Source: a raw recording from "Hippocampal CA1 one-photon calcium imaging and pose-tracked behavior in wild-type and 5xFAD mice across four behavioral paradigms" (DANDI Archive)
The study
The authors recorded dorsal hippocampal CA1 in freely moving wild-type and 5xFAD (Alzheimer's model) mice, given saline or the NMDA-receptor blocker MK-801, in open fields and a contextual fear task. The collection is for asking how CA1 cells represent place, movement, objects and context across days, genotypes and treatments.

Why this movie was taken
It is a control session: wild-type female F28, 11 months, in a round 98 cm arena on day 3 of 3, one day after saline, with no injection today. Neurons express GCaMP6s (AAV, CAG promoter; brighter when calcium rises), imaged through a GRIN lens. Left: fluorescence at fixed contrast. Right: local dF/F above each pixel's 30th percentile, diffuse background removed, black 0 to white +79.3%; field-wide changes show only on the left. The excerpt lasts 59.43 s, starting 377 s into the session; 178 frames, each averaging 10 (about 0.34 s), so faster events are blurred. Pixels 2.42 µm; motion-corrected, lossy-compressed video. Behaviour is not shown: speed was mostly 6-14 cm/s until about 18 s, then mostly lower, with a brief run near 38-40 s and 0-1 cm/s from about 42 s; motionless 40.0-43.7 and 49.1-50.8 s; auto-scored rearing in several bouts from 22 s. The clip was not chosen for its content.

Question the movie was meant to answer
Which spots in the field change brightness, when and for how long, and does this vary with the mouse's movement?

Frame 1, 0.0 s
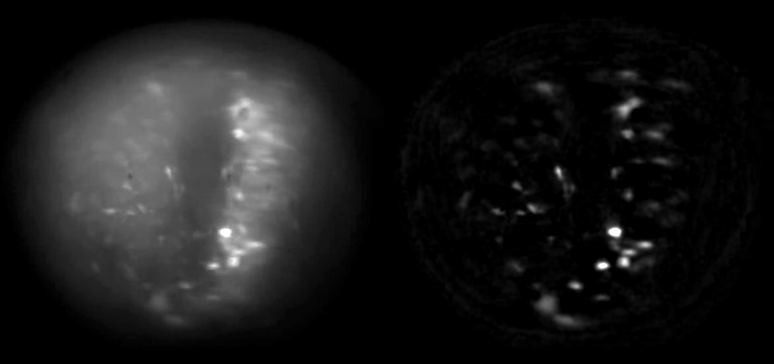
Dorsal CA1 of a freely exploring wild-type mouse is in a sparse firing state, with a minority of its labelled neurons holding raised calcium. CA1 pyramidal cells receive input from CA3 and entorhinal cortex. In other work many fire as place cells, in bursts when the animal crosses a particular location, while interneurons fire more continuously and often track speed. Each burst opens voltage-gated calcium channels and NMDA receptors. GCaMP6s reports the calcium within a few hundred milliseconds but fades over a second or more, so a spot records recent spiking rather than single spikes. CAG is not cell-type specific, so either class could be glowing.

The mouse is moving at roughly 6-14 cm/s. Several compact, soma-sized spots stand far above their own baselines, the strongest clustered along one flank of a dark band that is probably a vessel or an unlabelled gap. Fainter parallel streaks running away from that flank may be dendrites or obliquely viewed cells. The broad glow in the raw image, largely absent from dF/F, is mostly out-of-focus neuropil and resting indicator.

One frame cannot show whether these cells are rising or decaying. The test is whether the active set turns over, and whether it changes as the mouse slows, rears and stops.

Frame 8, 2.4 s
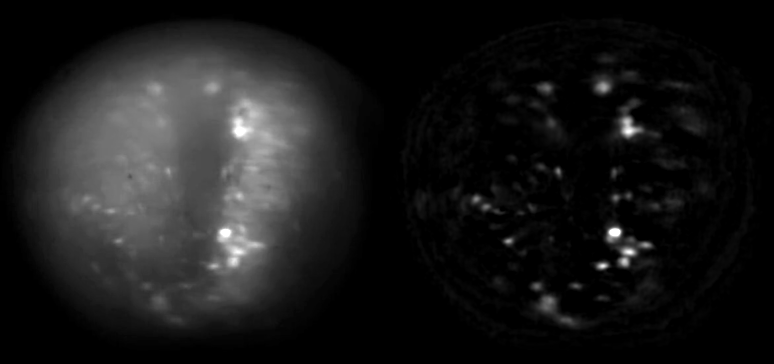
The active set is already turning over while the mouse keeps walking. Neurons that held calcium at the start are clearing it: the elongated spot on the other side of the dark band and its small neighbours dim gradually over the 2.4 s, as expected when spiking stops and GCaMP6s unbinds calcium.

From about 1.3 to 2.4 s a new group fires. A soma-sized cell at one end of the band goes from undetectable to bright within two or three frames, a cell on the bright flank climbs and is joined by an immediate neighbour, and several small spots, one with a thin streak that may be a process, light up on the opposite side. These fast rises probably mark new bursts.

Scattered cells replacing one another at steady walking speed fits place-cell sequences, but without position this is a guess. The brightest cell stays on throughout, either through sustained firing or repeated bursts; its display is saturated, hiding any modulation.

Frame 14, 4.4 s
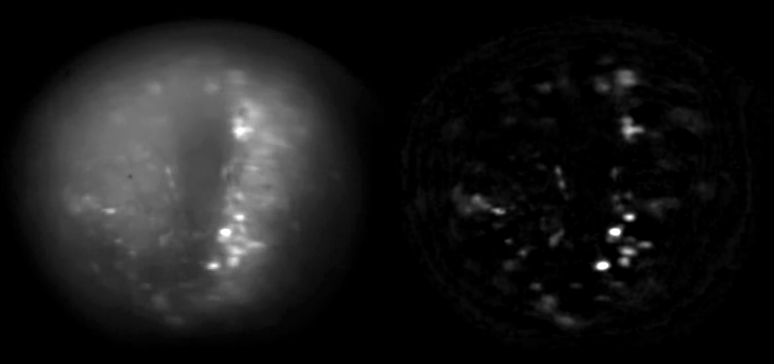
Handover continues at walking speed. Two neurons on the bright flank, on either side of the persistently active cell, fire within a frame or two of each other. One appears at 3.4-3.7 s and climbs through 4.4 s. The other was already bright at the start and had been clearing calcium until about 3.4 s, then jumps to saturation at 4.0 s, so it fires a second burst rather than joining for the first time. A third, blurrier and probably deeper cell rises at the far end of the band from 4.0 s.

The neurons that fired around 1.3 to 2.4 s are mostly clearing calcium: the cell at the end of the band and the upper flank pair fade over about 2 s. These fast rises and slow declines fit brief bursts followed by slow GCaMP6s decay.

Near-simultaneous firing by neighbours may be chance, since in other work neighbouring CA1 place cells do not share preferred locations (PMC12933062), though shared input is possible. Across the band, a second spot lights in line with an older one along its edge, either another cell or part of one process.

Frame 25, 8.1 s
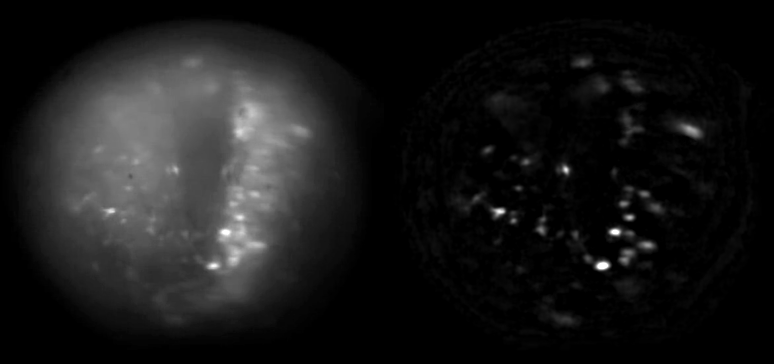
Activity is spreading into the sparser population across the dark band while the mouse keeps walking. By 5.0 s a spot there has fired strongly and a small neighbour has switched on, along with a pair of curved spots near the end of the band. The strong one stays bright, while the small neighbour and the pair fade over 1-3 s. More small spots join from 6.7 s, and a compact, probable soma on the band's edge goes from undetectable at 7.1 s to bright by 7.7 s. Because some rise while others fade, a focus shift alone is unlikely to explain this.

Beyond the bright flank, a blurred, probably deeper cell climbs more gradually from about 6 to 8.1 s, suggesting accumulating spikes. The flank's upper cluster slowly clears calcium.

The flank neuron that jumped at 4.0 s looks continuously saturated in dF/F, but that display is clipped. In the raw image it dims from 4.7 to 7.4 s and then brightens sharply by 8.1 s, so it fires a separate new burst rather than continuously. The streak at the band's edge fades along its whole length, favouring one process over two cells.

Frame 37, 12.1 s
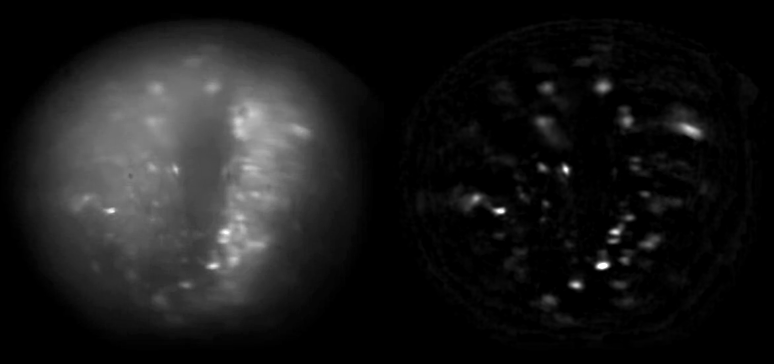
Individual neurons are now firing repeatedly as well as handing over to others, while the mouse's speed stays mostly in its walking range. The probable soma on the band's edge dips after its first burst, recovers modestly by 9.4 s, loses calcium to 10.7 s, then brightens sharply at 11.1-11.4 s. A blurred, probably deeper cell at the band's end, opposite the persistently active neuron, rises by 8.7 s, fades, and recovers at 12.1 s. Re-rises before full decay point to fresh bursts, so a prolonged signal need not mean continuous firing.

Other cells join in steps: a flank cell directly beside the long-active one by 9.1-9.4 s, a small group across the band at about the same time, then at 10.7 s a neighbour of the edge soma and a cell beyond the persistently active neuron. That last cell glowed at the start of the clip, so it is firing again. Several blurred cells follow at 11.4-12.1 s. The small group and some flank cells meanwhile clear calcium slowly.

Turnover at walking speed probably reflects changing position and inputs rather than speed alone, though unseen behaviour could contribute.

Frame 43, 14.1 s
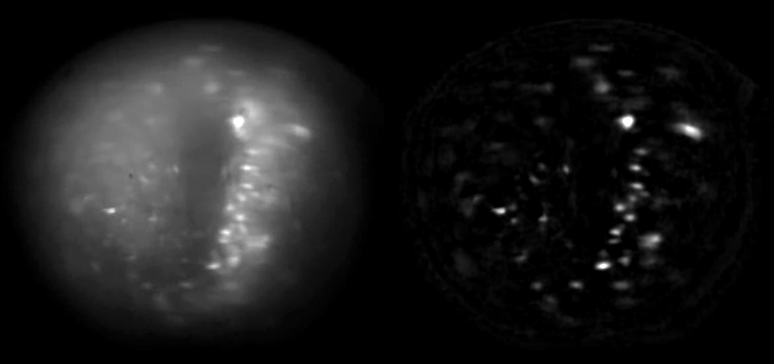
CA1 firing now shifts toward the flank's edge, where a new ensemble assembles one cell at a time. The upper flank cell, already faintly raised, climbs from 12.1 s to saturation by 12.8 s; both displays are then clipped, so whether it keeps firing to 14.1 s cannot be told. Below it, neurons fire by 12.8 s, one above them becomes visible by 13.8 s, and others in between and further along rise between 13.8 and 14.1 s. The starts jump both ways along the row, so this is not a wave spreading from cell to cell. Overlapping place fields or shared input are possible causes. Further out on the lower flank, a blurred, probably deeper cell group climbs from 12.1 to 13.4 s.

Across the band, the edge soma clears the calcium from its 11.4 s burst over about 2 s, and a blurred cell above it fades. Small spots appear nearby from 13.4 s, one with thin streaks that may be processes.

Several sharp spots gain as some blurred ones fade, so a slight focus shift may contribute. The staggered rises and the sharp edge soma's decay still favour real turnover.

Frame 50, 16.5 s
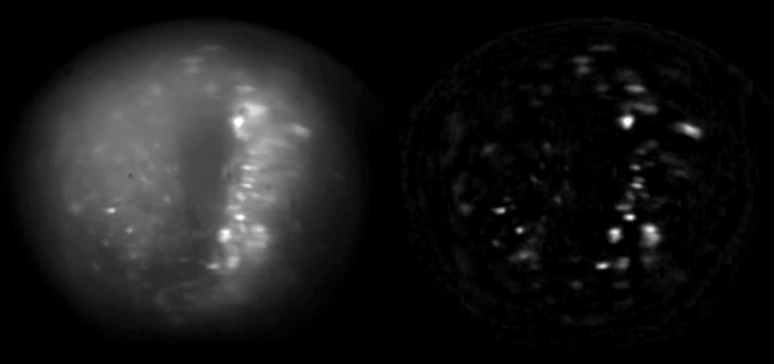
CA1 firing along the flank's edge peaks and then thins, while a smaller set of neurons takes over at walking speed. The edge row is brightest at 14.4-14.8 s, then most of its members dim together over the next 2 s, as expected if their bursts have ended and GCaMP6s is unbinding calcium. The exceptions show that each cell keeps its own timing. One lower-edge neuron, the cell that first fired near 4 s, refires at 14.1-14.4 s and stays bright. The persistently active neuron just below it, which had been dimming for several seconds, climbs again at 14.8-15.1 s, so its long signal comes from repeated drive rather than one event. Its outline widens from 15.8 s, so an overlapping neighbour may also be firing.

Beside them, a blurred, probably deeper cell group fades until 15.4 s, then brightens again to 16.5 s with a changed outline, which suggests another overlapping cell. Two more blurred cells appear beyond the upper flank cell by 15.4 s, as others at the band's end fade. Across the band, one small spot switches on at 14.8 s and decays slowly while earlier spots disappear. Sharp and blurred cells are both gaining and losing signal, so refocusing alone cannot explain the handover.

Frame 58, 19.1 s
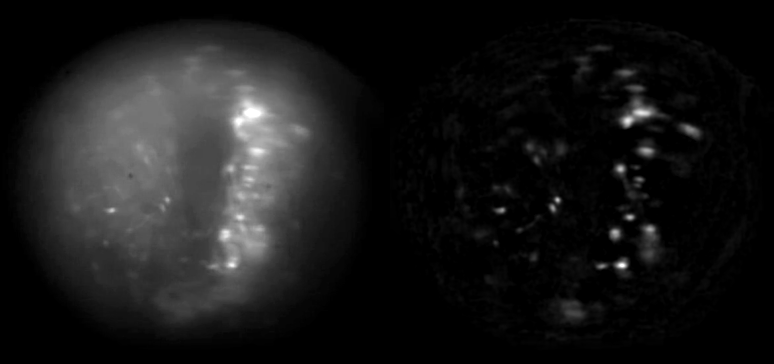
CA1 hands over in two steps, the second near the mouse's slowdown at about 18 s. First, single neurons fire: across the dark band, a compact cell near its edge jumps from faint to bright by 16.8 s, then clears calcium slowly. The lowest flank cell climbs to near saturation by 17.5 s and still looks bright at 19.1 s, but the raw image shows it fading steadily from about 17.8 s, so one large burst with slow clearance explains it without continued spiking. A thin beaded line also brightens beside an older spot, probably a dendrite or axon carrying calcium.

Between 18.1 and 18.8 s several cells join: an immediate neighbour of the compact cell, a blurred cell beside the upper flank cell, two more along the flank's upper half, and a diffuse patch beyond the band's end. One flank recruit trails a thin streak, probably a process.

The raw glow across the band dims by 19.1 s, possibly because neuropil activity falls with slowing, although a tissue shift could contribute. One slowdown cannot establish that speed recruited these cells; position or behaviour may have changed too.

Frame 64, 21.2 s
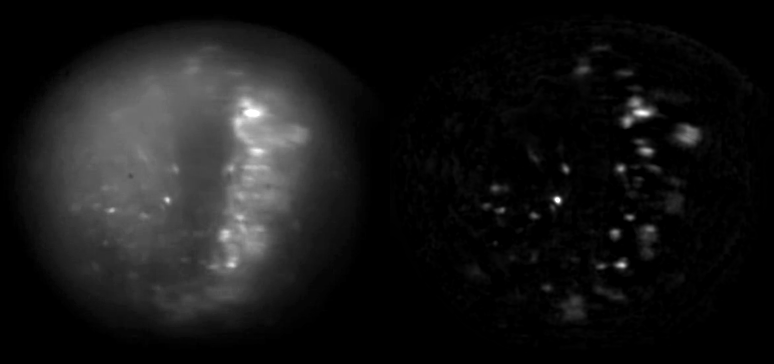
CA1 keeps recruiting neurons as the mouse enters its mostly slower period, so slowing does not simply silence the network. Across the dark band, the upper cell of the close pair near its edge refires: its raised calcium climbs sharply from 20.1 s to near saturation by 20.5-20.8 s, while its partner fades. A faint line extends from this cell toward older spots at 20.1-20.5 s, possibly a dendrite carrying calcium from the same burst, though a process of another cell could cross there. Above the pair, the band's edge soma, silent since its bursts before 14 s, begins firing again from 20.1 s.

On the outer flank, a narrow, blurred signal broadens into a rounded patch from 19.8 to 21.2 s, probably because a deeper overlapping cell starts firing. Another diffuse patch appears further along by 20.8 s. The upper flank's newest recruit stays near saturation, while several established flank cells, now including the neuron that was active from the start, slowly clear calcium. The raw glow across the band dims further, consistent with lower neuropil activity, but a focus change remains possible.

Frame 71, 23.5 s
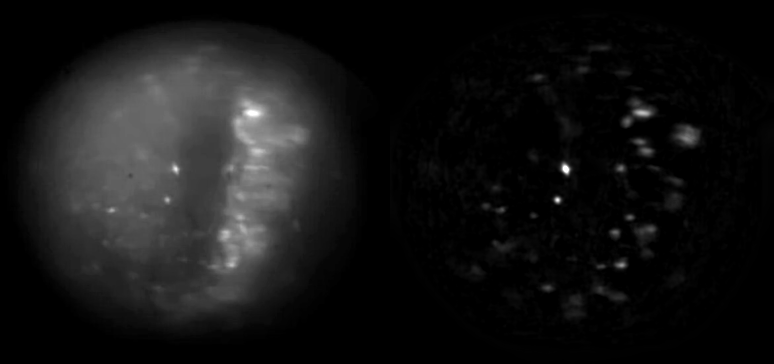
CA1 recruitment nearly stops as the mouse slows to about 1 cm/s and rearing is scored, while one neuron takes over as the strongest riser. The dark band's edge soma, which began refiring at 20.1 s, climbs stepwise from 21.2 s to saturation by about 22.5 s. Its rise lasts over 2 s, too long for a single brief burst, so it probably fired repeatedly and accumulated calcium. Meanwhile, the compact cell just below it clears calcium slowly after its 20.5 s peak.

Elsewhere, decay dominates: small spots across the band and much of the flank, including the upper cluster, dim gradually, as expected when spiking stops and few cells replace them. The raw glow also continues to fall, so the diffuse background and the recruitment of single cells decline together with speed.

At 23.2-23.5 s a faint, diffuse strip appears beyond the rising cell, with a small blurred spot at its far end. This could be out-of-focus neurites or neuropil, but tissue shift could also produce it. Fewer new cells may reflect less movement or less change of location, though one interval cannot show that.

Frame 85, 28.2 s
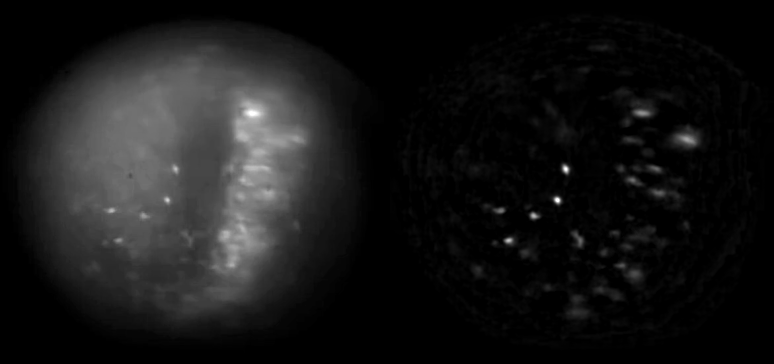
CA1 recruitment resumes while the mouse is still almost stationary, so the earlier lull was brief and slowness alone does not hold the network silent. Between 24.2 and 25.2 s, at about 1 cm/s, cells on both sides of the dark band fire: an oblique row lights up mid-flank, while two small spots on the opposite side brighten. The row peaks around 25.9 s and then clears calcium over about 2 s. Its alignment could mean neighbouring cells or one cell with a process. The lower of the two opposite spots stays high to 26.5 s before fading.

A short bout of movement follows, averaging about 7 cm/s from 26 to 28 s, and more cells join. The two cells at the band's edge keep separate timing: the upper one dims to 25.9 s, then recovers by 26.5 s; the lower keeps fading until 26.9 s and refires strongly by 27.5 s, so a shared focus change fits poorly. A crooked structure near the band's lower end appears by 26.5 s, peaks near 27 s and fades, probably a neurite or adjoining small cells. By 28.2 s another faint neighbour of the edge pair has jumped. The diffuse raw glow rises by nearly a tenth over this bout, as greater neuropil activity would produce, though a tissue shift could add to it.

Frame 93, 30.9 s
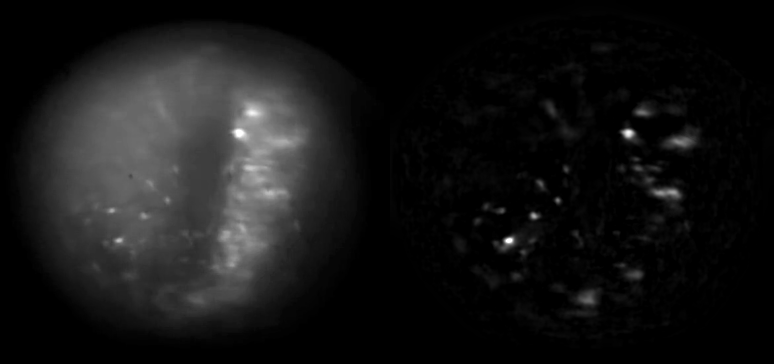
CA1 keeps firing through a few strong, separately timed neurons. On the bright flank, a soma-sized cell at the band's edge, just below the upper-flank neuron that has been bright since about 19 s, goes from undetectable at 28.5 s to strongly raised by 29.2-29.6 s, then stays high to 30.9 s. Across the band, a small spot that had been dimming jumps to saturation between 29.9 and 30.6 s, so it probably fired a fresh burst. A faint haze extending from it may be its neurites or neighbouring neuropil.

Between 28.5 and 29.2 s, the two bright spots at the band's edge dim together while an elongated streak appears beside them and faint lines emerge beyond the band's end. The streak is probably a dendrite or an obliquely viewed cell. Such a synchronous step could include a small focus shift, perhaps during rearing, as well as bursts ending. Refocusing poorly explains the later isolated refiring. A mid-flank elongated signal also brightens and persists.

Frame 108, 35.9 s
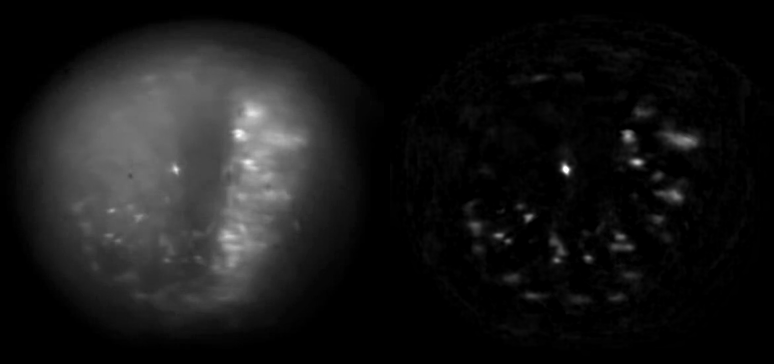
CA1 passes from one set of bursts to another, ending with a strong, isolated burst at the dark band's edge. From 30.9 to 33.6 s, neurons across the band clear calcium together. The cell that refired near 30 s loses much of its signal, and three spots nearer the band fade, as expected if spiking stopped and GCaMP6s slowly released calcium.

Between 32.6 and 33.6 s, a blurred mid-flank cell and a lower flank-edge cell become visible. The upper flank-edge cell that fired at 29.2 s broadens over the same step, so an overlapping neighbour or a slight tissue shift may contribute.

Recruitment then sharpens. A compact cell near the band's lower end, with a faint attached streak that is probably a process, rises by 34.6-34.9 s and begins to fade at once. By 35.9 s an upper-flank cell has climbed, and the band's edge soma, nearly silent since about 32 s, jumps to saturation within two frames. Its silent neighbours make refocusing a poor explanation. The mouse averages about 5 cm/s here, so this strong burst occurs during slow movement rather than either steady walking or stillness.

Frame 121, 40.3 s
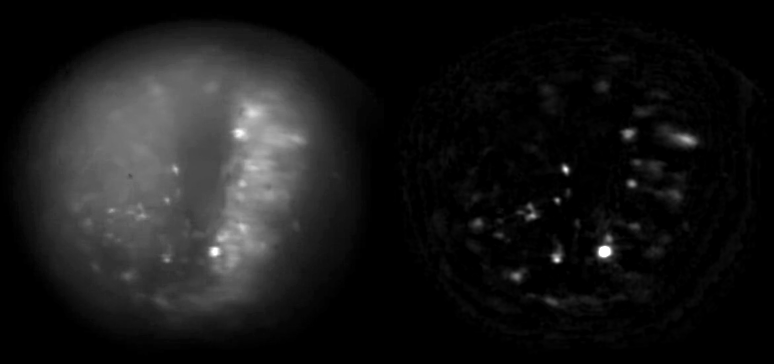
CA1 recruits neurons in sequence as the mouse goes from slow movement into a brief run and stops, ending with the strongest burst of this interval. By 36.6 s a second compact cell, across the band and beneath a hazy streak that is probably its process, saturates, while the compact cell that fired at 34.9 s goes on fading. An oblique line also lights up across the band and fades over about 2 s, probably a neurite carrying calcium. Below the band's edge soma, one small spot appears by 37.3 s, and the compact cell that fired at 27.5 s fires again at 37.6 s. The edge soma dims to 38.6 s, then refires fully at 39.0-39.3 s.

During the run, a lower flank-edge cell becomes visible by 38.9 s and saturates by 39.6 s. Faint streaks above it are probably its processes. It began before the mouse became motionless at 40.0 s, so stopping did not trigger it; the raw image shows it still brightening to about 40.3 s, too slow a rise for a single spike. Running drive or a new location could explain the burst, but one run cannot separate them. The diffuse raw glow stays high from about 36.6 s to the stop, in keeping with raised neuropil activity. As movement ends, another flank cell and two diffuse patches beyond the band's upper end emerge.

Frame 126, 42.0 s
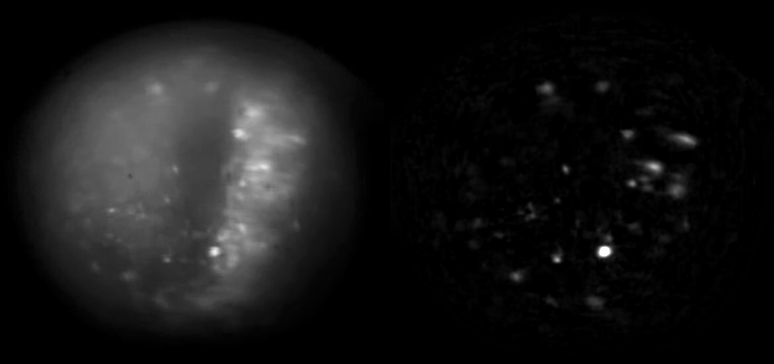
CA1 keeps recruiting neurons while the mouse is motionless, even as cells active around the run clear their calcium. Across the dark band, the edge cell, the small spots below it and the branched cluster fade gradually, as expected when spiking stops and GCaMP6s decays. The diffuse raw glow falls by almost a tenth from 40.3 to 42.0 s, as it would if neuropil activity dropped with movement, though a tissue shift could contribute.

On the bright flank, a faint elongated mid-flank cell climbs from 40.3 s to a peak near 41.3-41.6 s, and a blurred, probably deeper neighbour strengthens alongside it. One diffuse patch beyond the band's upper end sharpens by 41.0 s, and another emerges near the lower end. These signals build over about a second after movement stopped, so residual calcium from the run cannot explain them; new spiking probably does. In other work, CA1 cells fire during immobility in sharp-wave ripples, but also in synchronous groups outside ripples (PMC12517686), and the staggered rises here cannot identify either.

The lower flank-edge cell looks saturated throughout, but the raw image shows it fading from about 41.3 s, so its firing has probably ended.

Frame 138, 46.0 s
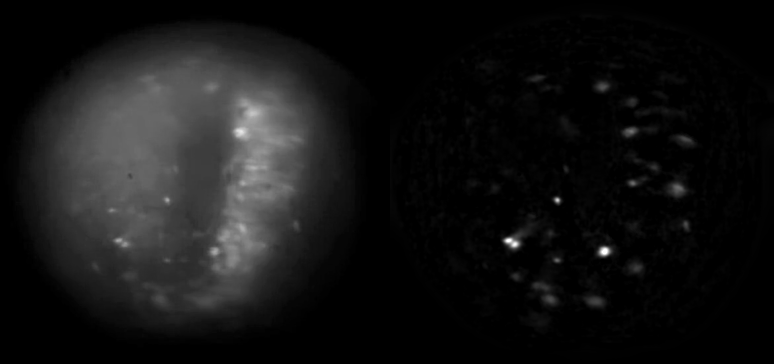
CA1 shifts from decay to new bursts while the mouse stays nearly still. During immobility, an upper-flank cell switches on by 42.6 s and the blurred mid-flank cell strengthens through 43.3-44.0 s, while its elongated neighbour clears calcium. Firing then moves across the dark band: a small spot below the fading edge cell, undetectable by 43.3 s, reappears by 44.0 s and peaks near 44.7 s. A touching pair follows, one member bright at 45.3 s and the other catching up by 46.0 s. This suggests two neighbouring cells, and the hazy streak from them may be neurites. Patches beyond both ends of the band rise at different times.

These bursts come too late to be leftover calcium from the run. Near-constant position argues against a place-field sequence; rearing, head direction or internally generated activity could contribute.

The lower flank-edge cell dims steadily in the raw image, so its earlier saturation was probably mostly clipped, slow decay after a large burst rather than continued firing.

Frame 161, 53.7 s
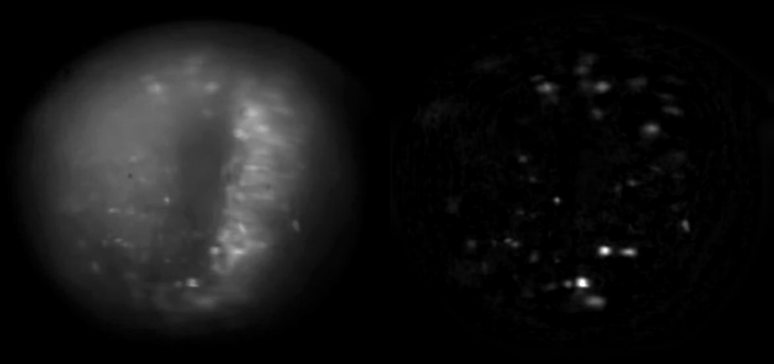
CA1 quiets while the mouse is nearly still, then fires fresh bursts as it becomes fully motionless. From 46.0 to 48.7 s the touching pair across the band and the small spot nearer its edge clear calcium with few replacements. One exception lies inside the dark band, where a small blurred cell appears at 48.0 s and fades over about 1.5 s, so the band is not wholly unlabelled. The pair fades to a trace by 53.7 s, which suits slow GCaMP6s decay after a large burst.

Between 48.7 and 49.0 s, just as the motionless period begins, the lower flank-edge cell rebounds, peaking at 49.4 s in the raw image, while a patch beyond the band's upper end and a small spot near its lower end appear by 49.4 s. At 50.0-50.4 s, with the mouse motionless, the small spot that fired near 44.7 s refires; the band's edge soma above it stays silent. Neither running nor a changing location readily explains these bursts. Internally generated activity is plausible, though sharp-wave ripples cannot be resolved here.

A neighbour of the flank-edge cell rises in two steps, at 50.7 and 52.7 s, so it probably fired twice. By 53.4 s another cell, directly beside the lower-end spot, saturates while that spot stays faint, so adjacent cells again keep separate timing.

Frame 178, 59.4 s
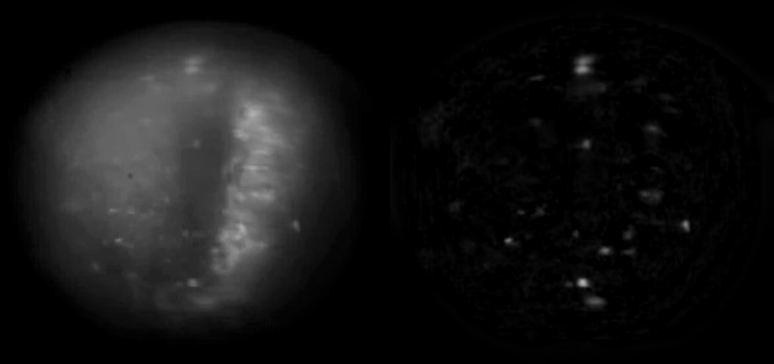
CA1 recruits another scattered ensemble while the mouse barely moves, then ends with a few strong bursts. By 54.7 s two mid-flank neurons and several small spots across the dark band fire. One mid-flank cell then fades; the other climbs until 55.7-56.4 s and dims into a divided outline, perhaps because a neighbour overlaps it. Across the band, one member of the touching pair refires by 56.1 s while its partner barely changes, and it loses about half its calcium over 3 s. The small spot that fired at 50.4 s disappears.

Two adjoining signals beyond the band's upper end rise by 57.4 s and peak near 58.8 s, also in the raw image, with a haze below that may be neuropil or out-of-focus processes. The lower-end and lower flank-edge cells decay slowly. At 58.8 s a small cell inside the dark band fires at the same place as one seen at 48.0 s, probably the same neuron bursting again.

Turnover thus continued during walking and near-stillness. Speed alone does not determine which cells fire, though this clip cannot separate place, rearing and internally generated drive.

